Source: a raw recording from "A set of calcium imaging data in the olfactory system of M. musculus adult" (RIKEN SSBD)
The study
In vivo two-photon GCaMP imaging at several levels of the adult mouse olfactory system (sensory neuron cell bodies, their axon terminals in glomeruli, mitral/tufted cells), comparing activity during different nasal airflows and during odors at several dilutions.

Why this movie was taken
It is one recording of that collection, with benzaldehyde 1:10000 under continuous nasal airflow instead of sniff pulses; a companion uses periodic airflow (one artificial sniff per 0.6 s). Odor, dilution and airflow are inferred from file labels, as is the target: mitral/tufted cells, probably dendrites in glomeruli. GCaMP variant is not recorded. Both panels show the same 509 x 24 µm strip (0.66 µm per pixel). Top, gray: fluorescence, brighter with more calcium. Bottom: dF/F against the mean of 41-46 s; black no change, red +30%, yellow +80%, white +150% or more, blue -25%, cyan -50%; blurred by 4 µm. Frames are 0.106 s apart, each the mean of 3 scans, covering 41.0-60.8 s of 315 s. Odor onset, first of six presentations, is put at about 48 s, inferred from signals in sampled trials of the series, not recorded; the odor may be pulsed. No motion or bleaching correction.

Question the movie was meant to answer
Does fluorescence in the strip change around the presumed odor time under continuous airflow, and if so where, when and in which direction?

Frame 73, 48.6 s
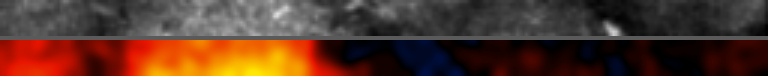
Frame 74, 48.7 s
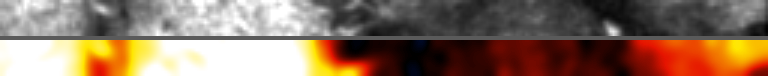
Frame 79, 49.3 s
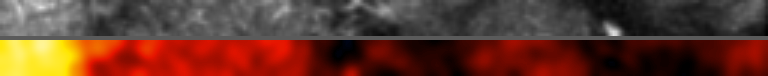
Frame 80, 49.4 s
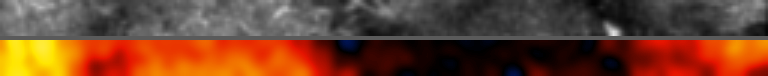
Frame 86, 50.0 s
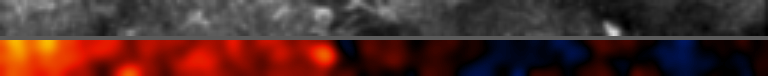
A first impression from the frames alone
Exactly two bursts about 0.7 s apart under nominally continuous airflow, then none. Seen: the responders surge at 48.6-48.7 s, collapse by 49.3 s, fire again at 49.4-49.6 s in nearly the same order, and then show no third synchronous surge for 10 s. The responders had no comparable rhythm before. Known: sniff-paced responses are expected with pulsed air, not constant flow. Inference: a short odor pulse sampled by residual breathing-related pressure changes, two odor pulses, or a damped bulb rhythm could all give two bursts. Stopping after two fits a brief stimulus gated by an external rhythm better than a self-sustaining oscillator.

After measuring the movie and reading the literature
Odor evokes two bursts despite steady airflow
In a single odor trial in one mouse under air labelled as continuous, four of four responding patches of the olfactory bulb lit up nearly together twice, about 0.7 seconds apart, and not again together in the next ten seconds; the cause is untested, and an odor stimulus that reached the nose in two parts is somewhat likelier than a rhythm made by the brain.

The cause cannot be settled here: odor, nasal pressure and breathing traces and presentations 2-6 are missing. What follows is one trial in one mouse.

Seen: 4 of 4 responding patches, probably glomerular tufts of mitral/tufted cells, rise at 48.65-48.83 s and again at 49.38-49.49 s, 0.66-0.76 s apart. At least three exceed five baseline standard deviations only in frames 74-85 of the 188-frame clip, so there is no third shared burst, although the broad patch alone shows a slow plateau at 51-53 s. A neighbouring patch is silent, two patches are unclipped, motion is small, and both bursts survive further frame averaging. Patch D is last both times, but the others change order in burst 2 within one frame, and fluorescence falls more slowly between bursts than after them in 4 of 4 patches. Activity need not stop fully between bursts.

The companion movie, same field with a sniff every 0.6 s, also shows exactly two bursts, each on a sniff, and none on the sniff before or after. Effective odor thus spans two sniffs, suggesting about 1 s of stimulus (inference). It is a comparison, not a replicate. The burst 2/burst 1 ratio matches across movies (r=0.90, 50 columns), but weakly within three of four patches. The interval differs, 0.72 against 0.63 s, so a leftover sniff clock is unlikely.

Untested: what made the second burst. The first reader preferred an external rhythm. Before odor, the combined sniff-following patches show at most about 3% of the companion's modulation, although patch A at 1.4 Hz and the silent patch at 1.5 Hz slightly exceed shuffled levels. Residual breathing is weakened, not excluded. A second rise as steep as the first in all four patches favours odor or flow arriving in two parts, about 50%. A circuit-made second volley is about 27%: the change of order and incomplete stop do not speak against it, but published steady airflow without odor gave no slow rhythm in rat.

The nearest paper opened describes multiphasic mitral/tufted responses to single inhalations in mice; what remains new is two shared bursts under air labelled continuous. The probable source, Iwata et al. 2017 (citation), was not read; the label Fig7-S7 suggests that the traces may be plotted there. The observation is confirmed; a brief stimulus is supported; gating by an external rhythm is not shown.

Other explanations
1. Circuit-made second burst: one odor step, shared inhibition, then a second volley or damped slow oscillation (about 27%, inferred). For: no measured sniff-like rhythm before or after; interval 0.72 s, not 0.60 s; order changes in burst 2; incomplete stop between bursts. Against: the re-rise is as steep as odor onset; steady airflow without odor gave no slow LFP rhythm in rat, and a study cited in a check saw no slow patterning during continuous odor.

2. Odor sampled by residual breathing, the first reader's leading idea (about 15%). For: 0.72 s is a possible breathing interval; A at 1.4 Hz and C at 1.5 Hz slightly exceed shuffled levels. Against: E, which follows periodic air strongly (0.40 at 1.67 Hz in the companion), shows no comparable rhythm before odor (0.010; at most 0.018 at 1.5 Hz). Flow too weak to excite these units could still meter odor.

3. Leftover artificial sniff or mislabelled airflow (about 5%). Against: no 1.67 Hz signal; interval not 0.60 s.

4. Motion, clipping, splicing or averaging (<3%). Against: small shifts, unclipped D and E, silent C, no duplicates, bursts survive extra averaging.

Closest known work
Nearest opened: PMC6597857, mouse, artificial inhalation, two-photon; inhalation-linked mitral/tufted responses can be multiphasic, rare or absent in sensory neurons. Same: cell class, method, multiphasic excitation. Differs: inhalation-triggered. What is left as new: two near-synchronous bursts under a label of continuous airflow, in one trial.
PMC3027679 (opened): rat, double cannulation; continuous deodorized flow produced no slow LFP rhythm. Differs: rat, LFP, no odor in that test.
PMC3432043 (opened): rat intracellular; cites absence of slow patterning during continuous odor stimulation. Differs: freely breathing rats.
PMC7378796 (opened): sniff-locking in mouse bulb; cites Iwata 2017. Differs: breathing animals.
PMC13330860 (opened): human bulb, a single sniff aligns theta oscillations. Differs: species, LFP, sniff-triggered.
PMC8059884, PMC7335155, PMC6397952 (opened): background; the first two cite the likely source.

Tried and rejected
Withdrawn after checking: that activity nearly stops in every unit between bursts (decay is slower there in 4 of 4 units) and that the order is preserved (E moves from third to first, within one frame). Weakened: the r=0.90 match, which is weak within A, D and E, while clipping in A and B may compress ratios. The deconvolution used hand-chosen decay times and is not relied on. Other dilutions: not available. Duplicates, motion, clipping, frame averaging: do not explain the bursts. Pre-odor rhythm: nothing comparable to sniffing, while the same measure found the artificial sniff in the companion. Ten searches found no report of paired bursts under continuous airflow; not proof of absence.

